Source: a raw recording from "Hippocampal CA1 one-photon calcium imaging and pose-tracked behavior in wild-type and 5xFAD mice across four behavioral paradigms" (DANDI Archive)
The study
A head-mounted miniscope images dorsal hippocampal CA1 through a GRIN lens in freely moving wild-type and 5xFAD (Alzheimer's model) mice, in open fields or a contextual fear task. The collection is for asking how CA1 cells represent place, movement, objects and context across days, genotypes and treatments.

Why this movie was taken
It is one of many recordings. Wild-type male F34, 13 months, explores a round 98 cm arena on day 3 of 3, one day after MK-801 (NMDA-receptor blocker, 0.3 mg/kg); no injection today. GCaMP6s brightens as calcium rises in active neurons. Left: fluorescence, fixed contrast. Right: local dF/F above each pixel's 30th percentile in the clip, diffuse background removed, black 0 to white +27.5%; field-wide changes show only on the left. The authors motion-corrected the video; lossy compression leaves blocky texture. Each frame averages 10 camera frames (about 0.34 s); 178 frames, 59.43 s, starting 124 s into the session; 2.53 µm per pixel. The behaviour video is not shown; scoring gives speed of 1-2 cm/s, by the wall throughout, and rearing for most of the clip.

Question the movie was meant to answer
Which CA1 cells or regions change in calcium during this minute, when and where, and does any change accompany the scored behaviour?

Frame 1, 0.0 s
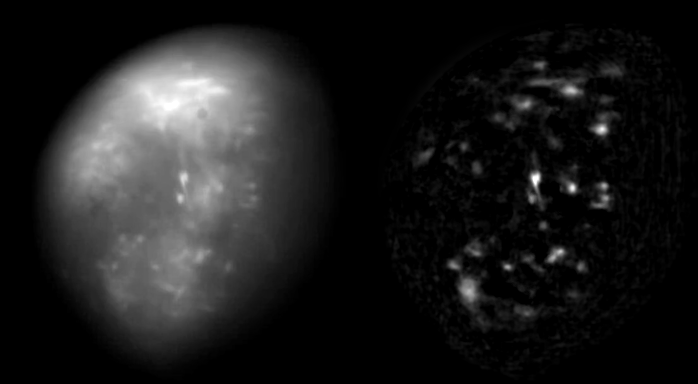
CA1 pyramidal neurons form a thin sheet in dorsal hippocampus, driven by CA3 and entorhinal input and restrained by local interneurons. At any moment only a minority normally fire. Spikes and bursts open voltage-gated calcium channels and, with synaptic drive, NMDA receptors; GCaMP6s reports the calcium as a quick rise and a decay over a second or more, so each bright spot reflects recent firing, not single spikes. The recording asks which cells are recruited while this 13-month-old wild-type mouse stays slow beside the wall, mostly rearing. MK-801 given yesterday should be largely cleared, so any lasting effect would probably involve altered plasticity and needs control sessions to detect.

The network is now in a sparse, distributed active state: roughly two dozen compact spots exceed their own baselines, separated by quiet tissue. The strongest is a central cell with tapering processes above and below its soma, perhaps an interneuron or an obliquely viewed pyramidal neuron; the smaller spot beside its lower process could be another cell. Broader, softer patches probably mix out-of-focus cells and neuropil. The bright raw-fluorescence regions may reflect indicator expression or depth as much as activity. One frame cannot show whether calcium is rising or falling, nor link it to rearing.

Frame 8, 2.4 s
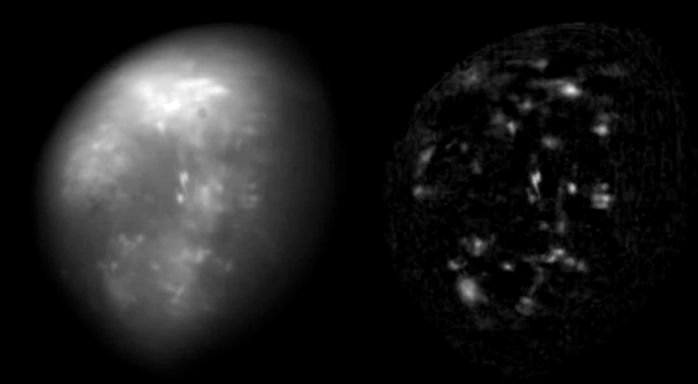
CA1 activity is turning over: some neurons are calming while others are recruited, so the active set changes with no obvious field-wide surge. The central cell and its neighbour to the right dim steadily over about 2 s, as expected when firing slows and calcium is cleared faster than it enters. The small spot beside the central cell's lower process instead brightens slightly at 0.3-0.7 s, while the central cell is already dimming, and only then falls; this different time course weakly favours a separate cell.

Between 0.7 and 1.3 s, several separated sites brighten: two cells above the central one, a patch at the left edge, and the lower-left cluster. One of the upper cells also appears in raw fluorescence. Such close onsets could reflect a brief shared CA3 or entorhinal volley, though a slight focus shift could contribute. A thin line brightens near the bottom, and another appears below the fading neighbour by 2.4 s; both are possibly active dendrites. Other cells stay bright, suggesting continued firing. Scored rearing pauses from 0.3 to 1.3 s, so these onsets begin late in that pause and continue as rearing resumes; one such coincidence cannot show a link.

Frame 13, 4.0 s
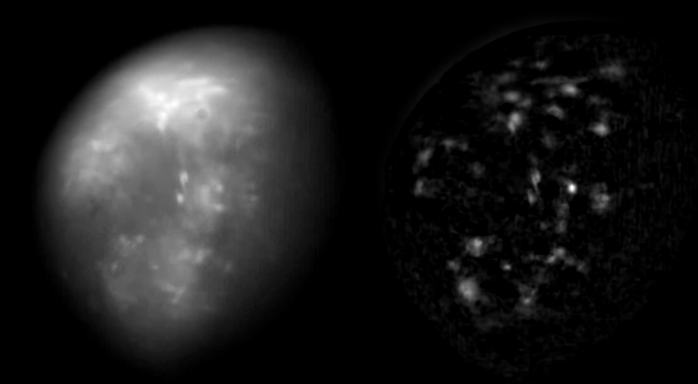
Two CA1 cells on the right of the central cell fire while most of the earlier active set winds down. The stronger event is in raw fluorescence: a small cell just below the right-hand neighbour starts brightening at 2.4 s and is about a third brighter by 3.0 s, then holds. It looks faint in the dF/F view because that cell's baseline in this clip is set high by its other activity. The neighbour, which had been fading, brightens from 2.7 s, climbs fastest to about 3.4 s and then holds its level. Plateaus longer than a frame or two suggest continued spiking or a burst still decaying slowly through GCaMP6s.

The faint strand below them is strongest at 2.7-3.0 s and weakens while both somata stay bright. It rises with the small cell, so it may be that cell's process, but neuropil or another cell's process is equally possible. Meanwhile the central cell, the broad cluster farther right and the bright upper cell all decline, so this is not a shared surge. Higher in the field, one cell grows from 3.4 s and fainter spots join it. A thin line also sharpens there, but a rim at the field edge hints at residual motion, so I trust these upper changes less.

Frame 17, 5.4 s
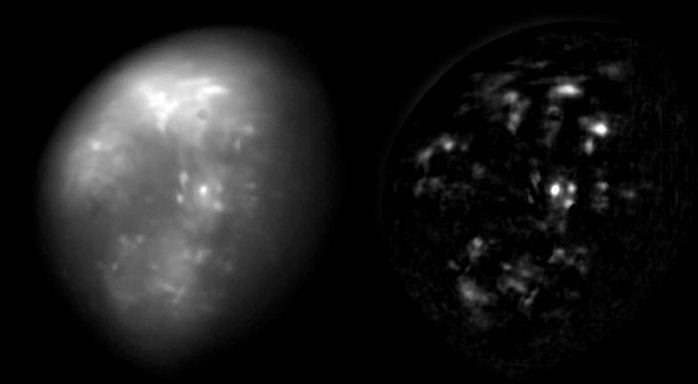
CA1 recruits a new group of neurons at about 4.7 s, while the earlier active cells keep winding down. A previously quiet cell between the central cell and its right-hand neighbour appears faintly at 4.7 s, jumps by 5.0 s and stays bright at 5.4 s. It also stands out in raw fluorescence, so it has probably fired a strong burst. The small cell just below the neighbour, already active, brightens again at 4.4-4.7 s, and higher up, an already active cell climbs sharply while a partner appears beneath it. The neighbour itself slowly dims, as do the central cell and its companion.

These onsets, within about one frame of each other, suggest a shared excitatory volley from CA3 or entorhinal cortex, perhaps with a brief lapse of inhibition, though coincidence is possible. Opposite changes in adjacent cells argue against a simple focus shift. The soft halo around the new cell is probably scattered light or neuropil. A left-hand spot brightens later, at 5.4 s, so recruitment is not all synchronous.

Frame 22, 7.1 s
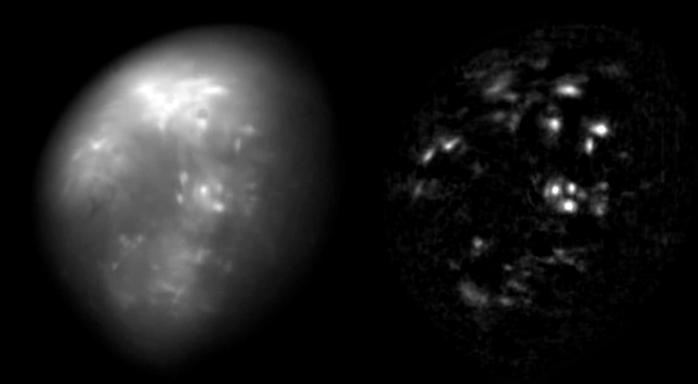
CA1 recruits cells in two steps here, while the burst in the 4.7 s recruit winds down. First, a cell in the upper field, faint at 5.4 s, climbs to a clear peak by 6.0-6.4 s and then eases slightly, the fast rise and slow fall expected of GCaMP6s after a short burst. Then, from 6.7 s, the right-hand neighbour recovers and the small cell below it, weak since its earlier onset, becomes one of the strongest sources by 7.1 s, also in raw fluorescence. The 4.7 s recruit between them and the central cell is already easing in raw fluorescence from about 5.7 s, so their rise is not simply its scattered light.

The partner beneath the upper right cell also rises late, perhaps through shared input. Two left-edge spots sharpen into slanted streaks, but the field-edge rim changes too, so motion may contribute. Lower clusters mostly fade, probably as out-of-focus cells and neuropil quieten. Even so, about 5% of the tissue area is active at 6.7-7.1 s, slightly more than before: firing is spreading among compact cells rather than narrowing. Rearing is scored throughout, so there is no change in it to compare.

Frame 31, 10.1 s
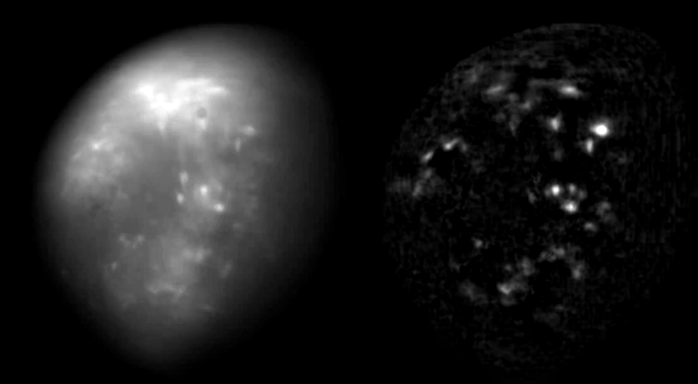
CA1 shifts from the central trio to an upper right cell, which probably begins a new burst as the older transients run down. That upper cell eases slightly around 8.1-8.7 s, then climbs from about 9.1 s to become the strongest source by 10.1 s, also standing out in raw fluorescence. The partner beneath it does not follow and weakens slightly, so any input they shared earlier no longer drives both equally.

Near the centre, the small companion of the original central cell fires at 7.4 s, stays up to about 8.7 s and then fades, while the central cell itself stays dim; this supports two neurons. In the trio, the right-hand neighbour fades early and steadily, the small cell below it stays strong until about 9.4 s before dropping, and the 4.7 s recruit partly recovers around 8.4-8.7 s, suggesting a few more spikes. Another small source just below and to the right emerges at 8.7 s, peaks near 9.4 s and eases, as after a short burst.

The left-edge streaks and lower patches also change, but raw texture on the left sharpens around 8-9 s, so a slight focus shift could contribute there. These staggered onsets suggest individual drive rather than one common volley. Rearing is scored throughout, so no link can be tested.

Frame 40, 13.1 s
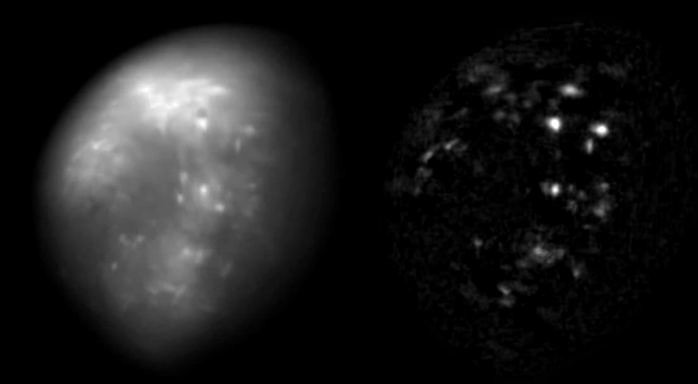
CA1 hands its strongest activity to another upper cell while most of the central group falls quiet. This cell, left of the upper right burster, stays modestly active until 12.1 s, then jumps by 12.8 s and remains bright at 13.1 s, also in raw fluorescence. So fast a rise in one soma, with no matching jump in its neighbours, fits a new spike burst opening voltage-gated calcium channels. A rim at the field edge marks motion around 10.7 and 11.4 s, but is not evident during this onset.

The upper right cell stays near its peak until about 12.1 s, then eases, suggesting its firing continued for a while before slowing; display clipping could hide smaller changes. In the central group, the small lower cell and right-hand neighbour run down, whereas the 4.7 s recruit stays strong, probably through repeated spiking. Softer patches to its right and below strengthen by 13.1 s, perhaps from out-of-focus cells or neuropil. Persistence thus varies cell by cell; rearing remains untestable.

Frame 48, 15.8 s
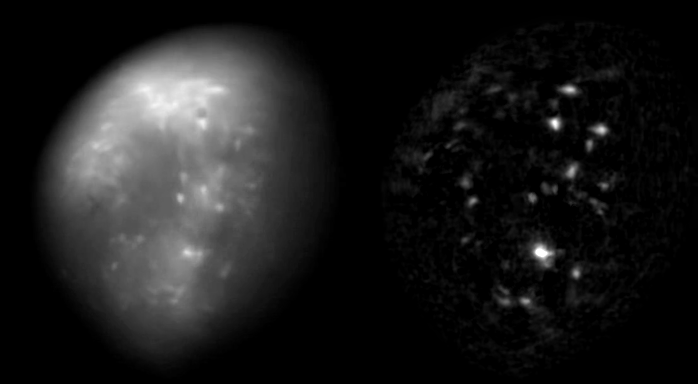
CA1's strongest activity now moves to a lower cell, while the 4.7 s recruit finally winds down. A compact soma emerges at 13.4 s from the soft patch below the central group, builds until about 14.8 s and stays near display maximum through 15.8 s, with raw fluorescence still edging upward. This stepwise climb suggests a spike train repeatedly adding calcium before GCaMP6s can decay. A field-edge rim marks motion at 13.4 s, but the rise outlasts it. The surrounding halo is probably scattered light with some neuropil, so part of the earlier soft patch may have been this cell.

The central cell's small companion fires again, rising from 13.8 s to a peak near 14.4 s and then fading, as after a brief burst; the central cell does not join it. Between 14.8 and 15.4 s, a cell above and right of the recruit, two left-hand spots and one lower-right spot brighten, possibly through shared input, although the left-hand texture also shifts. The upper cells ease only slightly, so activity spreads without a general surge.

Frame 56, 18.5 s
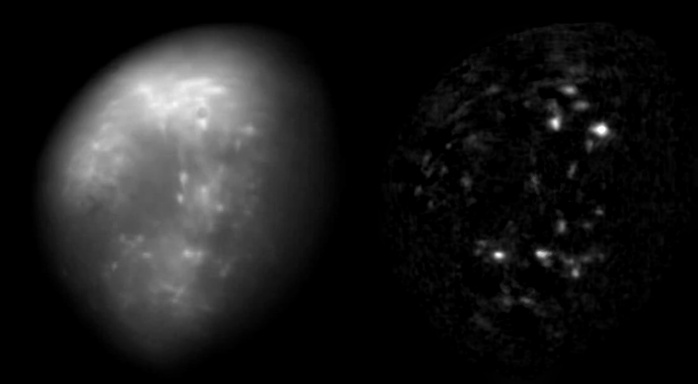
CA1 brings in a second set of cells at about 17.8 s while the lower cell's spike train winds down. The lower soma stays bright to about 16.8 s, then dims steadily. Its halo shrinks with it, as expected if much of that halo was its own scattered light. A cell above it appears at 16.5-16.8 s with a faint strand reaching toward the central group. The strand fades by 17.1 s and the soma declines more slowly, so the strand may be a dendrite or neuropil, though motion near then weakens this.

At 17.8-18.1 s, three cells start together: a previously quiet cell to the left of the lower cell, the upper right burster and the original central cell. The central cell looks weak in dF/F because its baseline in this clip is high, but its soma brightens by about a fifth in raw fluorescence. Such a shared onset across the field could reflect common CA3 or entorhinal input, or chance. The burster's partner does not follow and the lower cell keeps dimming, which favours drive to particular cells. Softer lower-right patches also strengthen, while the companion and left-hand spots fade.

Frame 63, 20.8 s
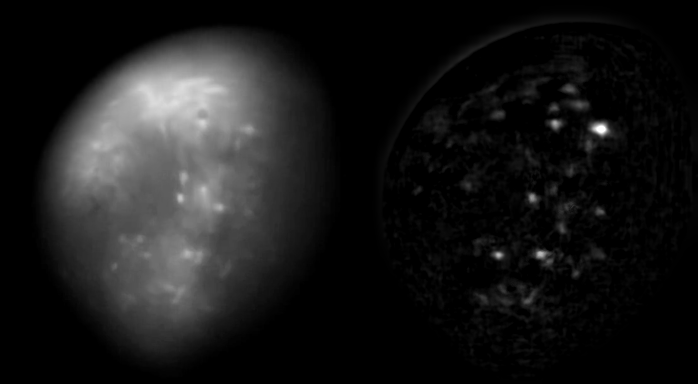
CA1 narrows its activity again: one cell keeps firing, most of the 17.8 s set runs down, and a single central cell joins. Diffuse fluorescence across the whole field also falls by about 7% from 18.5 to 19.8 s, which could be quieter neuropil, blood flow or focus. The upper right burster stays near display maximum through 20.8 s and its unclipped raw signal hardly falls, longer than a single brief burst would probably hold it, so spiking likely continues. The left-hand cell recruited with it dims steadily, so even if a common input started both, it did not sustain them equally.

By 20.1 s a compact central soma has switched on, also in raw fluorescence, and it eases slightly by 20.8 s, as after a short burst. It sits where the small companion of the original central cell was. The central cell itself only decays, strengthening the case for two neurons. The soma persists while the field-edge rim changes, so motion alone is unlikely.

The upper left burster fades and lower-right patches quieten, while the lower cell holds a modest level. Faint late spots coincide with a stronger rim and are less secure. Rearing pauses only at 18.9-19.2 s, after the fall in diffuse signal has begun, so the pause did not start it.

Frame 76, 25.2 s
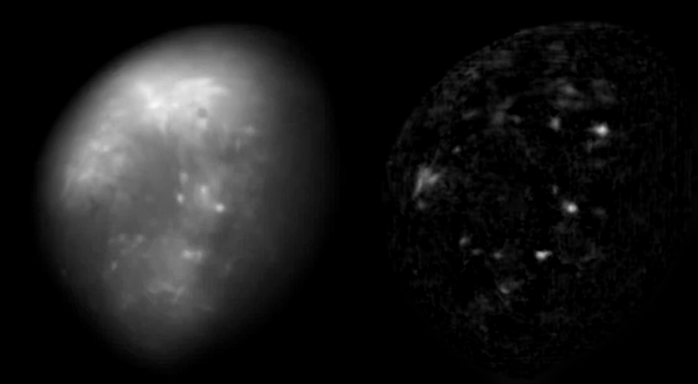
CA1's central group re-ignites at about 21.2 s, then the network quietens as most of these transients run down. Two cells right of the central companion switch on within 0.7 s, also in raw fluorescence. The upper, probably the 4.7 s recruit, has fallen below half its peak by 23.8 s, whereas the lower stays strong before dimming. Their near-joint onset suggests shared excitatory drive. Their different decays suggest the lower cell received or generated more spikes, and argue against it being the upper one's scattered light. The soft tail beneath them fades early, so it could be neuropil or a dendrite.

The lower cell fires again by 21.8-22.2 s, peaks through about 22.8 s and then eases, while the cell to its left keeps fading. The upper right burster finally winds down, suggesting slower spiking.

A fan-shaped left-edge patch builds from 23.8 s, perhaps from active processes or neuropil, but a focus shift is also plausible there. Scored rearing stops at 24.1 s, when the central, lower and upper right cells have all been fading for a second or more, so the end of rearing did not cause the lull.

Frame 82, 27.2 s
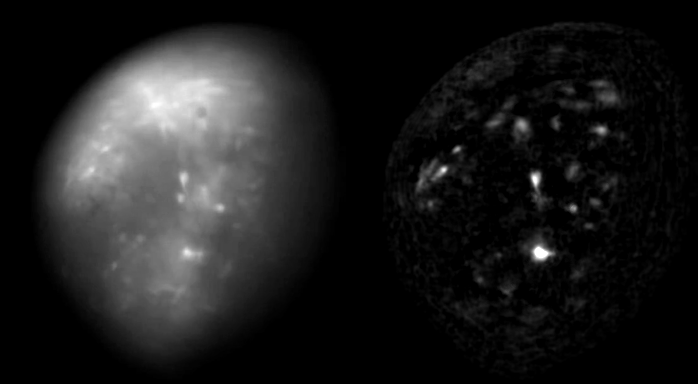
CA1 moves from a lull into a new recruitment step, led by the lower cell and then probably the original central cell. The lower soma, still dim from its last transient, fires again at 26.5 s and reaches display maximum by 26.9 s. Its halo appears with it, probably as scattered light. The central cell begins at 26.9 s and is intense at 27.2 s, also in raw fluorescence, with a tapering process extending below its soma. Such steep rises suggest fresh spike bursts, with calcium or fluorescence spreading along the proximal dendrite. A softer upper cell or neuropil patch builds alongside them from 26.5 s, and one right of the central cell joins last.

Diffuse fluorescence over the whole field also rises by about 7% from 25.9 to 27.2 s, which could be neuropil, blood flow or focus. The rise is not uniform recruitment, because the upper right burster and the lower cell of the right-hand pair keep fading. Scored rearing resumes at 25.9 s, about half a second before the lower cell fires; this one sequence fits a rear-related change but does not establish it.

The left-edge fan narrows to a compact bright tip, suggesting an active cell within it, although a strengthening field-edge rim leaves a focus or tissue shift possible there.

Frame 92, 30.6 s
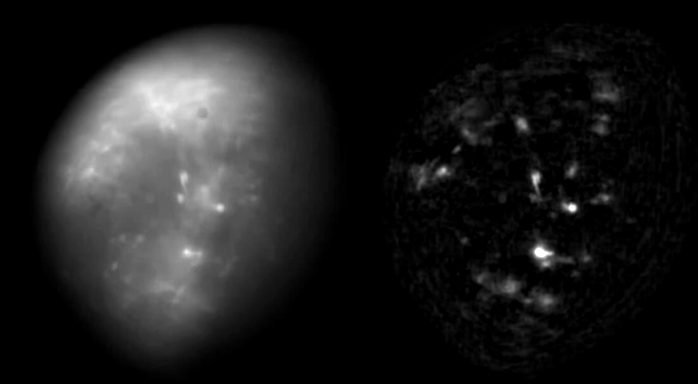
CA1 now sustains the lower cell's firing, lets the central cell's burst decay and recruits one of its right-hand cells. The lower soma stays at display maximum throughout, and its unclipped raw signal steps up again near 29.5 s, so repeated spiking probably keeps reloading calcium. The central soma stays strong to about 28.2 s, then dims gradually. Its thin lower process is clearest at 27.9-28.2 s and fades with it, which supports a dendrite belonging to this cell, possibly with calcium entry from back-propagating spikes. The cell above and to its right peaks at about 28.2 s and then eases, as does the bright tip of the left-hand fan, now a compact cell.

The lower cell of the right-hand pair begins to rise at 28.9 s and is near maximum by 29.5-30.6 s, also in raw fluorescence. The central cell's companion rises weakly at 29.5 s. Both start as the central cell declines, which fits separate drive to each.

From 29.5 s, soft patches below the lower cell strengthen and diffuse fluorescence reaches its highest level so far near 30 s, probably through neuropil and out-of-focus cells. Scored rearing pauses from 27.8 to 29.3 s; the pair cell starts before it resumes, so rear onset did not trigger it.

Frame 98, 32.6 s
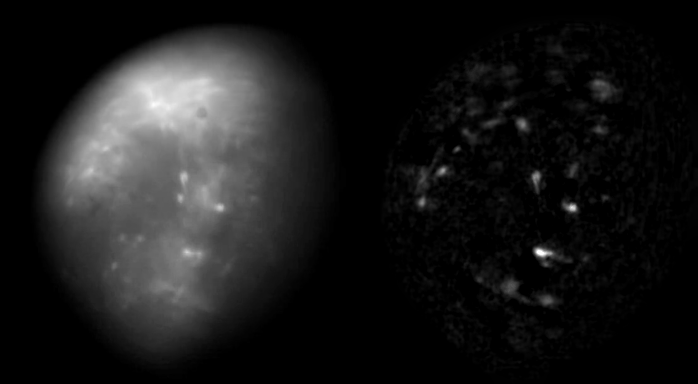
CA1 enters another lull: the three leading cells wind down together, with little new recruitment to replace them, and diffuse fluorescence across the field falls by about 6%. The lower soma's bright area shrinks steadily from about 31.2 s and its halo contracts, suggesting that its long spike train has slowed and calcium is being cleared. A tapering extension to its right remains visible, either a proximal neurite or a small adjacent cell, since raw fluorescence shows a second spot there. The lower cell of the right-hand pair eases gradually, so its burst was probably not renewed. The central soma and its lower process continue their slow joint decay, again fitting one neuron.

A compact left-edge spot emerges by 31.9 s and persists as the nearby fan thins to a slanted streak, while a soft upper right patch strengthens from the same time. These may be a newly active cell and neuropil or out-of-focus cells, although a focus change could contribute, even to some of the shared dimming. Scored rearing pauses from 32.2 s, after the decline is well under way, so the lull does not begin with the pause.

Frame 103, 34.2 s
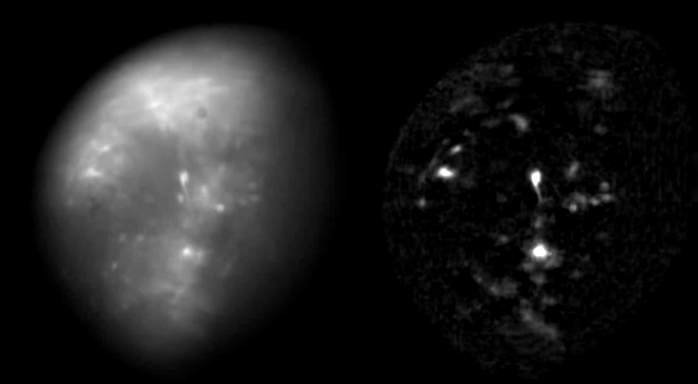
CA1's lull ends as the lower cell and the central cell fire again together, followed by a left-hand cell and a small group on the right. Both somata begin rising by 33.2 s and are near display maximum by 33.6 s, also in raw fluorescence. They also rose almost together around 26.5-27.2 s, which could mean shared excitatory input. However, the lower cell fired without the central one at 13.4 and 21.8 s, and the central cell fired as the lower one faded at 17.8 s, so two joint episodes could easily be chance. The central cell's lower process brightens with its soma, as expected if spikes bring calcium into a proximal dendrite. The lower cell's rightward extension instead fades as its soma brightens, which favours a separate cell or a focus effect over a neurite.

The left-hand cell climbs from 33.9 s and is intense by 34.2 s, while small spots appear one after another to the right of the fading right-hand pair. Soft patches near the lower cell probably mix neuropil and scattered light. Scored rearing resumes at 32.8 s, about half a second before the joint onset, as it did before the onset at 26.5 s; two cases are too few to separate from coincidence.

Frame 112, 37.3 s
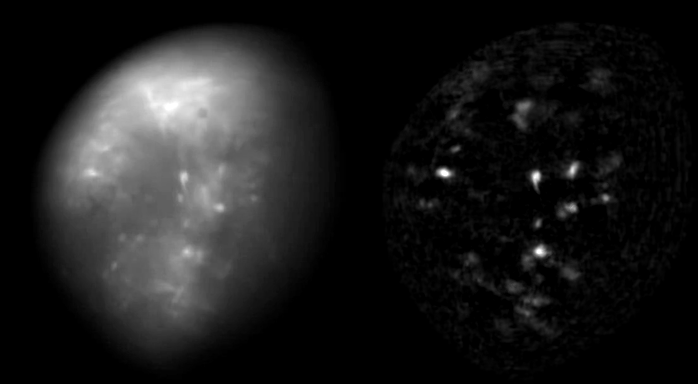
CA1 adds two cells to the recent set, then most of the strong transients decay together. A cell to the right of the central one, just rising at 34.2 s, is bright by 34.9 s and eases after about 35.6 s. A small cell between the central and lower cells brightens over the same interval, then fades slowly. Their rise about 1 s after the central and lower cells could reflect continuing shared excitation or separate inputs.

The central cell and the left-hand cell hold high to about 35.6 s before easing, suggesting some continued spiking, whereas the lower cell and its halo shrink earlier. The central cell's lower process shortens as its soma dims, again fitting a dendrite.

By 37.3 s the lower cell of the right-hand pair recovers beside a softer source. An upper patch broadens and the lower oblique band breaks up, but the field-edge rim and raw texture change too, so a tissue or focus shift could contribute to these late changes.

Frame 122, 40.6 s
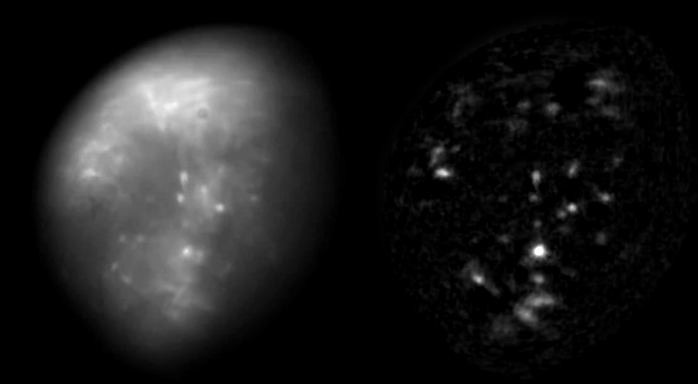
CA1 passes its firing from the right-hand pair to a lower-left cell and then back to the lower cell. The lower cell of the right-hand pair completes its recovery by 37.9 s, also in raw fluorescence, then dims steadily, as after one burst. By 39.3-39.6 s a lower-left cell has switched on with a slanted tail, perhaps a proximal dendrite or neuropil.

The lower soma, lower until 39.6 s, jumps by 40.0 s and stays near display maximum at 40.6 s, so it has fired again; it is too early to tell one burst from a longer train. The central cell does not join this time and keeps dimming, as it also failed to do at 13.4 and 21.8 s, so any common input to these two cells is at least not obligatory. The central cell's small companion rises weakly by 39.6 s as the lower process fades, again favouring two neurons.

Softer patches below the lower cell and at the upper right strengthen late, probably from neuropil or out-of-focus cells, although residual motion could contribute there. Rearing is scored throughout, so none of these changes marks a change in it.

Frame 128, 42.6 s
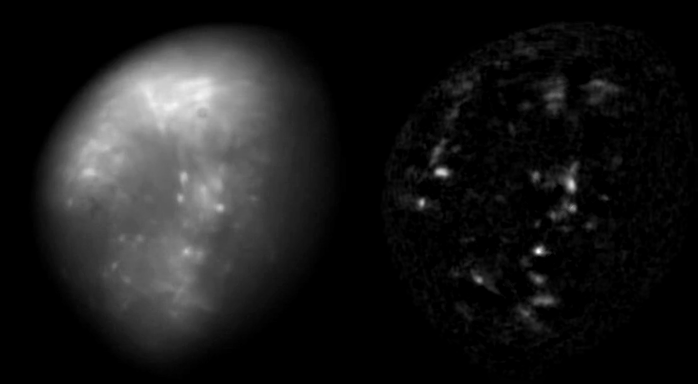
CA1 shifts its firing from the lower cell to a left-edge cell and then to a soma in the right-hand group. The lower soma is strongest to about 41.0 s, then shrinks steadily with its halo, as expected after a short burst.

The left-edge cell, in the same place as the spot that emerged at 31.9 s, appears faintly at 41.3 s, is clear by 41.6 s and then holds roughly steady, also faintly visible in raw fluorescence. The right-hand soma appears at 41.3-41.6 s and builds to 42.6 s, suggesting repeated spikes outpacing calcium clearance. It lies where the central cell's original right-hand neighbour was, so that cell has probably become active again after a long silence. A forked extension above it could be dendrite, or overlap with the oblique source already active there. The lower cell of the pair dims until 41.6 s and then partly recovers, so the two may share some late drive.

The central cell and its lower process keep fading together. An upper patch strengthens gradually, probably from neuropil or out-of-focus cells. The left-hand cell stays bright, so this is turnover, not a surge.

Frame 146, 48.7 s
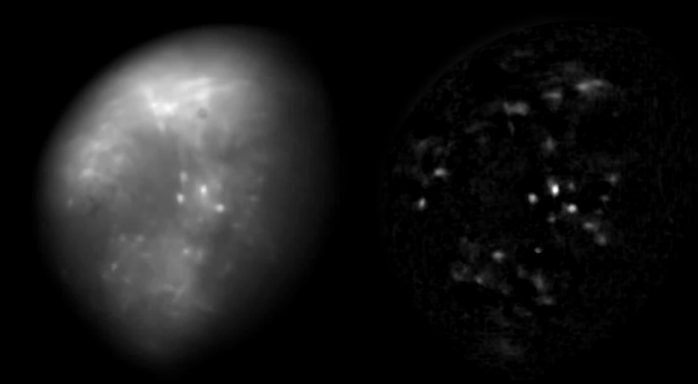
CA1 hands its firing on in two steps. First, the lower cell, fading at 42.6 s, fires again by 43.6 s and stays strong to about 44.7 s, while the lower cell of the right-hand pair climbs to display maximum by 44.0 s. A small source below and to the left of the pair cell joins at 43.6-44.0 s. It is brightest near 44.3 s and fades while the pair cell is still rising or holding, so it is probably a second cell rather than the pair cell's dendrite; the faint bridge between them may be neuropil or overlapping light. Both main cells then decline, the lower one to a trace by 48.7 s, so neither sustains its spiking.

Second, a soma between the central cell and the right-hand group starts at 46.3 s and reaches display maximum by 46.7 s as the central companion switches on; both are bright in raw fluorescence, and the left-edge cell brightens again with them. The soma's position matches the 4.7 s recruit. Shared input or disinhibition could explain this grouping, or chance. All three start before scored rearing pauses at 46.8-47.9 s, so the pause did not trigger them.

Upper and lower-right patches strengthen late, but altered raw texture makes a focus shift possible.

